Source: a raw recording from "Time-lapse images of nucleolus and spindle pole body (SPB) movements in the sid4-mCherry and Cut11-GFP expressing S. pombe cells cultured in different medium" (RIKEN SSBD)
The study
Live fission yeast grown in five media (YEA with 3% glucose as reference, YEA with 0.04% glucose, YEA with NH4Cl, EMM, EMMG) were filmed to study how nutrients affect movements in the nucleus. Each medium was imaged on a single day.

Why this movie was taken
It is one of several fields of cells in EMMG minimal medium (glutamate as nitrogen source), not chosen for any event. Green: Cut11-GFP, nuclear envelope. Magenta, taken about 5 s after green: a red marker of uncertain identity, listed as Sid4-mCherry (SPB), but the dataset is named "nucleolus" and the body is about 1 µm wide, so it is probably nucleolar; do not assume it is the SPB. Overlap is white. Spinning-disk maximum projections of 41 planes 0.2 µm apart, lightly smoothed, so depth is lost and envelopes can look like mottled discs; cell bodies are faint. 61 frames, 30 s apart, 0 to 30 min; 0.16 µm per pixel (field about 82 µm). Ten black frames are missing files. Contrast is fixed; no bleaching or drift correction. No stimulus is recorded; temperature and time in the medium are unknown.

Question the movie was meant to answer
How, if at all, do the nuclear envelope and the red-marked body move or change over 30 min in this medium?

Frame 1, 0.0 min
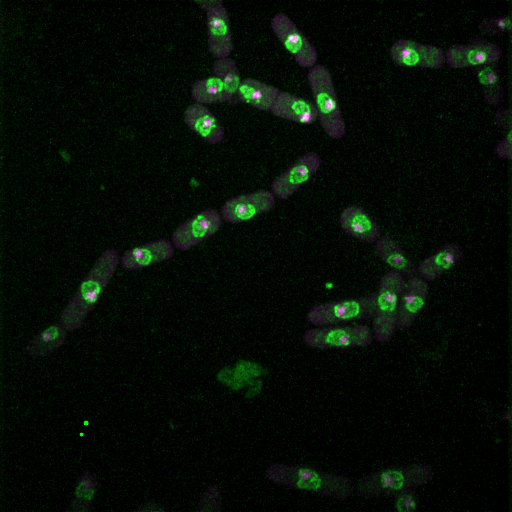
These are fission yeast, rod-shaped cells that grow at their tips and divide across the middle. Cut11, a transmembrane nucleoporin, marks the nuclear envelope through its pore complexes and, in other work, also gathers at the spindle pole bodies in mitosis. The envelope stays largely closed through mitosis. In interphase, microtubule bundles attached to it push against the cell tips and keep the nucleus near the middle. The nucleolus, where ribosomes are assembled, normally fills one side of the nucleus, opposite the spindle pole body. Because nitrogen quality tunes growth and ribosome production, the experiment asks whether nuclear motion differs in glutamate medium.

Most cells now look like interphase: each clearly resolved cell has one compact nucleus, and I see no elongated or dumbbell-shaped envelope that would indicate anaphase. Usually one red-marked body, about 1 µm across, sits toward one side of the nucleus, which suits a nucleolus better than a small spindle pole body. In the upper cluster, two abutting cells hold their nuclei toward opposite far ends, so they are probably recently divided sisters. One has an irregular envelope with Cut11 puncta; the other's body lies at the nuclear edge, perhaps bulging outward, though projection and the 5 s channel delay could exaggerate this. Motion cannot be judged yet.

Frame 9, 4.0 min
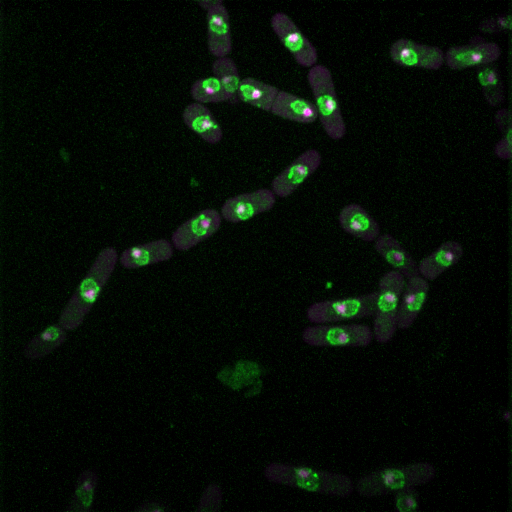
The interphase nuclei are jostled and deformed but stay anchored: each keeps roughly its place in its cell, and the envelope changes outline within 30 s to a few minutes. The long cell near the lower end of the chain forms a pointed corner by 0.5 min and is rounder again by 4 min. Such brief corners fit microtubules pushing or pulling on the envelope, though microtubules are not labelled. In the upper-right pair, one nucleus has become elongated along the cell; that cell is only about 8 µm long, so deformation is likelier than anaphase.

The red-marked body mostly keeps its side of the nucleus, as expected of a tethered nucleolus. In the sister with the bulge it stays at the edge throughout, so the 5 s delay alone cannot explain it, and it shifts slightly toward the cell tip, perhaps by nuclear rotation.

The roughly 14 µm cell near the bottom is probably entering mitosis. A Cut11 patch resolves into two spots about 0.9 µm apart by 1.0 min; they brighten and are about 1.7 µm apart by 4.0 min. In other work Cut11 is recruited to the spindle pole bodies from prophase to mid-anaphase (PMC5981266), so these are probably the duplicated poles being parted by a short, unlabelled spindle. Pore clusters remain possible, but would not be expected to separate steadily. The nucleus has not elongated.

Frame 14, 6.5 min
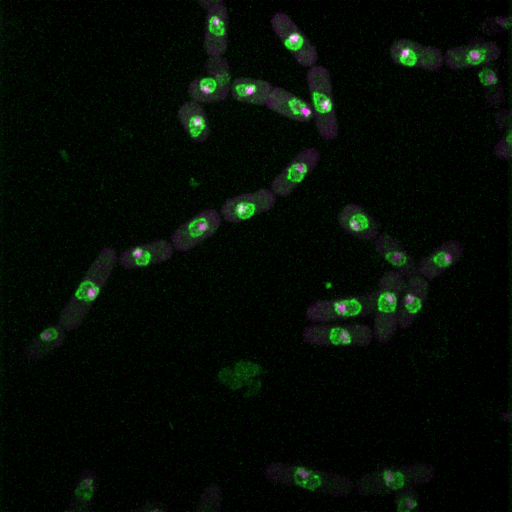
The sister pair in the upper cluster has just separated, a sudden mechanical event within 30 s. The two cells stay in a straight line through 6.0 min; by 6.5 min they bend at the former division plane and their facing ends look rounded. In other work, glucanases digest the primary septum and surrounding wall until turgor pressure snaps the daughters apart and bulges the new ends. That probably happened here, and it supports the earlier sister assignment. The push passes to touching neighbours: the short cell below swings round and the long cell beside the pair tilts. Their nuclei are carried along, so this displacement is cell movement, not nuclear transport.

The edge-placed red body survives the jolt, so its position is stable. The elongated nucleus in the upper-right pair is rounder again, supporting deformation over anaphase. In the long bottom cell, the two Cut11 spots persist and part further, from about 1.7 to 2.1 µm, which strengthens the case for spindle poles and mitosis. The nucleus is only slightly longer, as expected while a short spindle waits in metaphase, a stage of little or no elongation (PMC6391065).

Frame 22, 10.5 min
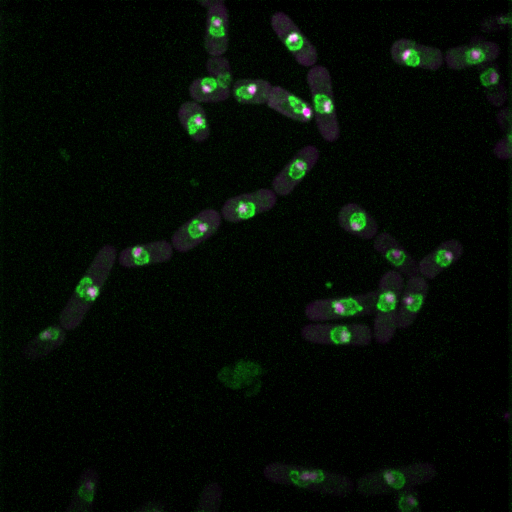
The roughly 14 µm cell near the bottom is probably passing from metaphase into early anaphase. Its two Cut11 spots hold about 2.1 µm apart to 7.5 min, weaken by 8.5-9.0 min and no longer stand out by 10.0 min, consistent with Cut11 leaving the poles as anaphase proceeds. Over the same minutes the envelope lengthens along the cell, from about 4.8 µm at 7.0 min to 5.6 µm at 10.5 min, with Cut11 mainly around two end lobes and the red body drawn across the middle. This fits a closed nucleus with an unlabelled spindle pushing the poles apart. A stretched red body suits a nucleolus, which remains and is pulled out with its rDNA in other work, better than a spindle pole body. Further lengthening would confirm division.

Elsewhere, interphase nuclei deform in place. In the separated sisters, one nucleus narrows behind its tip-facing red body; in the other, the body shifts to the nuclear edge facing the new end, by nuclear rotation or reshaping. The cells have largely settled after their snap apart.

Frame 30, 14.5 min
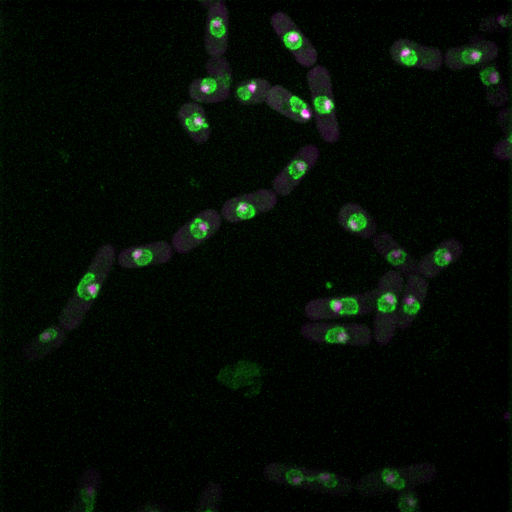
The long bottom cell is now clearly in anaphase, confirming the earlier reading. Its envelope narrows at the middle by 12.0 min, then resolves into two small daughter nuclei joined by a thin Cut11-bearing bridge. End-to-end length grows from about 5.5 to 8.5 µm in 4 min, roughly 0.7 µm/min, a pace typical of spindle elongation in this yeast. An unlabelled spindle is probably pushing the poles apart while the membrane remodels around it without general breakdown. A brighter Cut11 patch in the bridge at 14.5 min could be pores gathered at the midzone, where other work finds local pore disassembly before the nuclei part.

The red body has split, with a share in each daughter on the side facing the bridge. That is expected of a nucleolus whose rDNA trails the other chromosome regions, and further weakens the spindle-pole reading.

Interphase nuclei stay in place but deform. The short cell below the sisters carries a Cut11-rich projection on the same flank as before the cells snapped apart, so it re-forms at, or persists from, one place; a lobe on the opposite side at 13.5 min is gone by 14.5 min, as passing microtubule force could produce. The tip-facing red body remains put.

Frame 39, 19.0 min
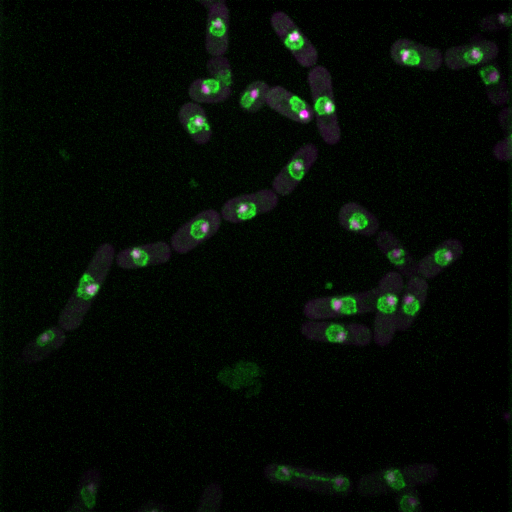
The dividing nucleus in the long bottom cell is in late anaphase, its unlabelled spindle probably still driving the poles apart. The end-to-end length of the dividing nucleus grows from about 8.5 to 12 µm, roughly 0.8 µm/min with no evident pause, carrying the daughter nuclei toward opposite cell ends. A narrow, speckled Cut11 bridge still links them at 19 min, so nuclear separation is not evident. The midzone patch no longer stands out, so I cannot confirm local pore disassembly. Each rounded daughter retains a red-marked body, as expected of an inherited nucleolus.

In the upper cluster, the shorter sister pivots further from about 17 min, probably about residual wall contact with its sister. Its nucleus turns with it, so this is mainly cell movement. The other sister's red body stays at the tip-facing edge.

The short cell below keeps its Cut11-rich projection on the same side throughout; it is longest at 17.5 min, about 1 µm, and looks hooked by 19 min. Locally remodelled envelope is now as plausible as passing microtubule force. In the roughly 15 µm cell near the lower end of the chain, a Cut11 patch has brightened at one end of the nucleus by 19 min; a pore cluster or a spindle pole body are both possible. Other interphase nuclei remain anchored.

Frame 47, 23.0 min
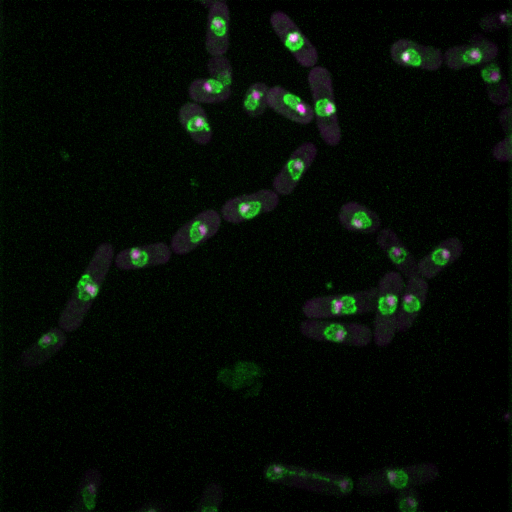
The dividing nucleus continues late anaphase, with its spindle, if still intact, probably pushing the daughters toward the cell ends. Its end-to-end length grows from about 12 to 14 µm, nearly spanning the cell. The average, roughly 0.5 µm/min, is slower than before and could reflect the daughters reaching the cell ends. A thin, slightly bowed Cut11 bridge still joins them, though Cut11 thins beside one daughter, so nuclear separation has not been shown.

A second cell is probably entering mitosis. In the roughly 15 µm cell near the lower end of the chain, the Cut11 patch at the nuclear end resolves into two spots about 0.9 µm apart by 21.5 min and 1.3 µm by 23.0 min, as in the first cell, which fits separating spindle poles; pore clusters are not excluded.

In the separated sisters, the tip-facing red body finally moves: it holds position to 21.0 min, then retreats about 1 µm from the tip with its nucleus while staying at the nuclear edge. It is therefore positioned with the nucleus, not fixed to the cell tip.

Several interphase nuclei briefly form points opposite the red body; one in the chain, pointed at 20-21.5 min, largely rounds up by 22.5 min. If the body is nucleolar, that is where the spindle pole body normally sits, so microtubule forces there are a plausible cause. The short cell's envelope projection persists.

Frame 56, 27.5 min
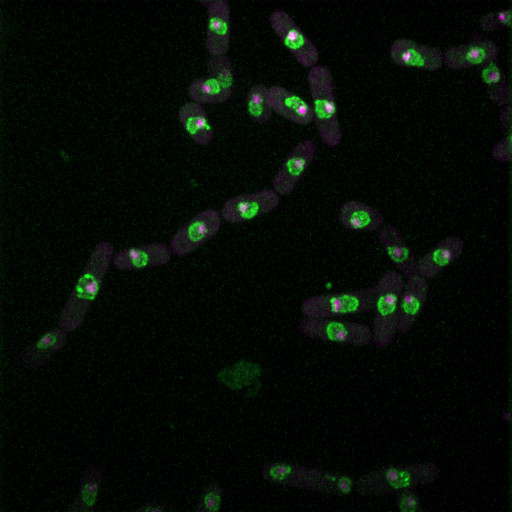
The dividing nucleus has probably separated, completing its closed division. The Cut11 bridge spans most of the gap at 23.0 min but is missing from its middle by 25.0 min, leaving short remnants on both sides. By 27.5 min a speck remains near one daughter, and the other keeps a Cut11 patch on its bridge-facing side, probably as bridge membrane is reabsorbed. In other work, dismantling of midregion pore complexes triggers local envelope breakdown and then spindle disassembly (PMC11148042); here I see only the loss of Cut11. The daughter opposite the speck moves about 0.7 µm back from its cell end, consistent with lost spindle push, though the spindle is unlabelled. Both keep red-marked bodies. No septum can be judged.

Two other cells are probably in early mitosis. In the roughly 13 µm neighbour, one bright Cut11 patch appears by 25.0 min and has become two spots about 1.1 µm apart by 27.5 min, as expected of separating spindle poles. In the long chain cell, the two spots part from about 1.3 to 2.4 µm, one of them capping a brief envelope bud at 25.5 min.

The tip-facing sister's nucleus and red body retreat further to 25.5 min, then move about 0.9 µm back toward the tip. The shorter sister pivots further, carrying its nucleus and red body with it.

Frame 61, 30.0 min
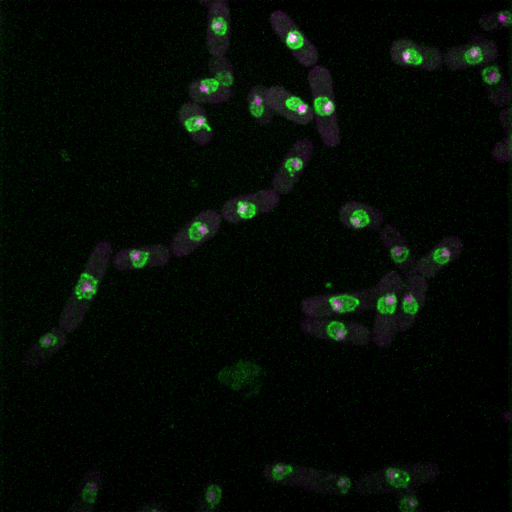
Two nuclei continue what is probably early mitosis. In the neighbour of the divided cell, the two Cut11 spots separate from about 1.1 to 1.9 µm, repeating the first cell's course before anaphase; with nuclear elongation still to come, this suits a short spindle. In the long chain cell the spots reach about 3 µm apart and fade at 30 min, also without elongation; the pole reading there is less certain, because pore clusters could contribute.

An interphase nucleus at the upper end of the chain undergoes a rapid, mostly reversible envelope deformation. By 28.5 min it extends a Cut11-outlined lobe of about 1-1.5 µm toward one cell end, then draws most of it back by 29.5 min, leaving a small beaded tail at 30 min. The red body stays on the other side, so transient microtubule force near an opposite spindle pole body is plausible, though neither is labelled. In contrast, the short cell's persistent envelope projection is slightly longer, which supports lasting local membrane remodelling.

The divided daughters stay apart and their bridge remnant fades, consistent with completed nuclear separation.

Over 30 min, interphase nuclei mostly stay anchored while their envelopes flex, and the red body moves with its nucleus; large displacements come from anaphase or cell pivoting. One field cannot attribute this to glutamate.

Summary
Fission yeast nuclei here show two regimes. In interphase, each nucleus stays near one place while its Cut11-marked envelope flexes within 30 s to minutes. Microtubules probably supply both the anchoring and the deforming forces, though none are labelled. The red-marked body keeps to one side of the nucleus and moves with it.

In mitosis, one roughly 14 µm cell carries out closed nuclear division. Two Cut11 spots, probably spindle pole bodies, part from about 0.9 µm (1.0 min) to 2.1 µm (7.0 min) and fade as the envelope elongates (by 10.5 min). By 14.5 min two daughter nuclei, each with a red body, are linked by a Cut11-bearing bridge. The figure lengthens at about 0.7-0.8 µm/min, then more slowly, reaching roughly 14 µm at 23.0 min, probably pushed by the spindle. The Cut11 bridge is interrupted by 25.0 min and its remnant fades, so nuclear separation is probably complete; I could not judge the septum. Two more cells probably enter mitosis: the neighbour (one patch at 25.0 min, two spots 1.9 µm apart at 30.0 min) and, less certainly, the long chain cell (spots from 21.5 min).

Cell separation moves nuclei passively: two sisters snap apart between 6.0 and 6.5 min, and the shorter one keeps pivoting, carrying its nucleus along.

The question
The movie answers partly. The envelope changes shape continually in interphase while the nucleus stays anchored (4.0, 14.5, 23.0, 30.0 min), and the red body shifts modestly, usually with its nucleus; the tip-facing sister's nucleus makes an excursion of about 1.5 µm from the tip and partly returns (21.0-27.5 min). Large displacements come from anaphase (10.5-23.0 min) or from whole-cell movement (6.0-6.5 min and later pivoting). The red body stretches and splits in mitosis (10.5-14.5 min). With its micrometre width, this favours a nucleolus over a spindle pole body, as does the pair of Cut11 spots parting away from it, without proving identity. Small motions cannot be quantified securely: projection hides depth, the channels are 5 s apart, and drift is uncorrected. Without the other media and replicate days, nothing seen can be attributed to glutamate.

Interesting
1. The short cell's nucleus carries a Cut11-rich projection on one flank, visible from 0.5 min, inconspicuous just after the sisters' snap, persisting or re-forming on the same side and longest at 29.5-30 min. It could be excess envelope membrane or a microtubule-held tether. I am fairly sure it exists, unsure of its cause. Film it in 3D with labelled microtubules, then depolymerise them.

2. Some red bodies bulge beyond the Cut11 outline, most clearly in the tip-facing sister (0-30 min). The bulges point different ways in different cells, so a fixed channel offset cannot explain them. The envelope there may be poor in pores over the nucleolus. Confidence is moderate. Test with a verified nucleolar marker, a pore-independent envelope marker and simultaneous two-colour imaging.

3. Several envelopes briefly point away from the red body (20-23 min; a lobe at 28.5 min mostly retracts by 29.5 min), and in the long chain cell a Cut11 spot, possibly a spindle pole body, caps such a bud at 25.5 min. Microtubule force at the pole is plausible, but the sample is small and that cell may be mitotic. Label tubulin and a verified pole protein, and ask whether contacts precede each deformation.

